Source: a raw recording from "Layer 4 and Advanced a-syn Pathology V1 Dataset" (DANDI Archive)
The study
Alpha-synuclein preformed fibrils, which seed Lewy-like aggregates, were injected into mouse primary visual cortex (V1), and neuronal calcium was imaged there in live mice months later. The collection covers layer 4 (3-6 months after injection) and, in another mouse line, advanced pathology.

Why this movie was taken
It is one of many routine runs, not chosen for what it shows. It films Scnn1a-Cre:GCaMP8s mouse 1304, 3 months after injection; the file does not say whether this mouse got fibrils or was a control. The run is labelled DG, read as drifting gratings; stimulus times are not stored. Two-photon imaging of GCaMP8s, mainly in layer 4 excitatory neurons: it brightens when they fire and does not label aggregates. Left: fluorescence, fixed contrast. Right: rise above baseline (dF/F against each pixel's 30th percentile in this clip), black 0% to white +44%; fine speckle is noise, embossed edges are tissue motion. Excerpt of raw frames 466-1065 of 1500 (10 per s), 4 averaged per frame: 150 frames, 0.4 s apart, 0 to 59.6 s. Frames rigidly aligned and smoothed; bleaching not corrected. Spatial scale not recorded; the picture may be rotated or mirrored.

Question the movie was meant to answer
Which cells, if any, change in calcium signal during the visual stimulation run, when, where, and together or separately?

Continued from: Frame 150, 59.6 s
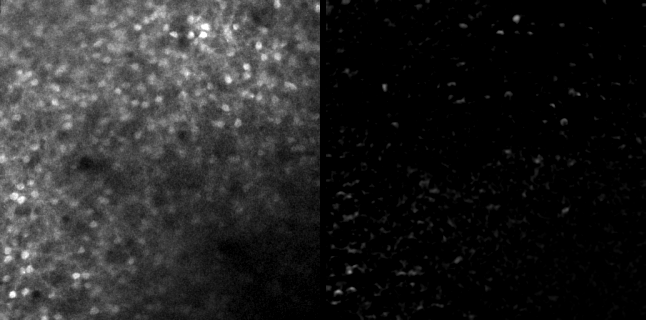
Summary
Layer 4 excitatory neurons receive thalamic and local input. When they fire, calcium enters and GCaMP8s brightens, fading quickly unless spiking continues. Throughout this minute, small, changing sets of neurons fired in brief bursts, on top of a diffuse signal that swung between broad rises and near-total lulls. That signal probably includes dendritic and axonal calcium.

The swings were paced: the diffuse signal rose and fell about every 4.0 s for the whole clip, all over the field, with lulls near 4, 8, 11, 15, 24, 28, 31.6, 35.6, 39, 44, 48 and 55.6 s. Broad recruitment followed, for example at 9.2, 16.8, 29.2, 32.8, 37.6, 40.4, 44.4 and 49.6 s. Within each swing firing often passed between neighbours: one dense-patch cell stayed bright at 34.0 s as its partner faded, and another strengthened at 40.8 s as recruitment collapsed.

Gratings shown on a regular schedule, reaching differently tuned cells, would explain this pattern best. Tissue movement accompanied a few surges but did not follow the four-second cycle, and resting somata kept their outline between surges and lulls, so focus change is unlikely to drive the swings.

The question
Largely answered for when and where. Scattered neurons across the well-labelled tissue change, including in the dense patch, along its border and near the lower edge; at least one in the poorly labelled region fires at about 57.6 s. Many rise together early in a swing (40.4, 49.6 s), but they start and stop separately (34.0, 40.8 s), some fire late in the swing (42.4, 58.8 s), and one peaked in a lull (39.6 s). Of 259 measured somata, 53 followed the four-second cycle, though leftover neuropil signal may inflate that number. Many bright somata show no clear rise.

Visual drive is probable but not proved, because stimulus times are missing. Four other grating runs, one from this mouse at the same age, one at 6 months and two from other mice, also carry a four-second component. The one spontaneous run compared, from another mouse, does not, and there only 1 of 247 somata was locked. Which cells prefer which grating cannot be read. Nor can the movie show an alpha-synuclein effect, because treatment is unknown.

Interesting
1. Diffuse signal and many somata followed a four-second cycle, peaking about 1 to 1.5 s after each rise began. It probably marks grating presentation; in layer 2/3 of mouse V1, neuropil follows gratings more reliably than single cells do (PMC5519560). Confidence is high for the cycle, moderate for the cause. Test with the stimulus log and a grey-screen run in the same mouse.

2. A small site in the bright cluster, probably two adjacent neurons, fired when the diffuse signal was falling, at 22.8, 26.8, 34.8, 42.4, 46.8, 54.8 and 58.8 s. These may be cells driven by the end of a grating, or released from inhibition then. Confidence is high for the timing, low for the mechanism. Test by varying grating duration.

3. Three neighbouring dense-patch neurons were active together at 40.4, 45.6–46.4 and 49.6 s, and the upper two also at 33.6 and 56.4 s. The upper two were more correlated (0.5) than nearly all neighbouring pairs; the third was not unusual. They may share tuning or input, or excite one another. Confidence is moderate that the pair is linked, low about the mechanism. Test with correlations over all 1500 frames within and between repeats of one grating, and single-cell photostimulation.

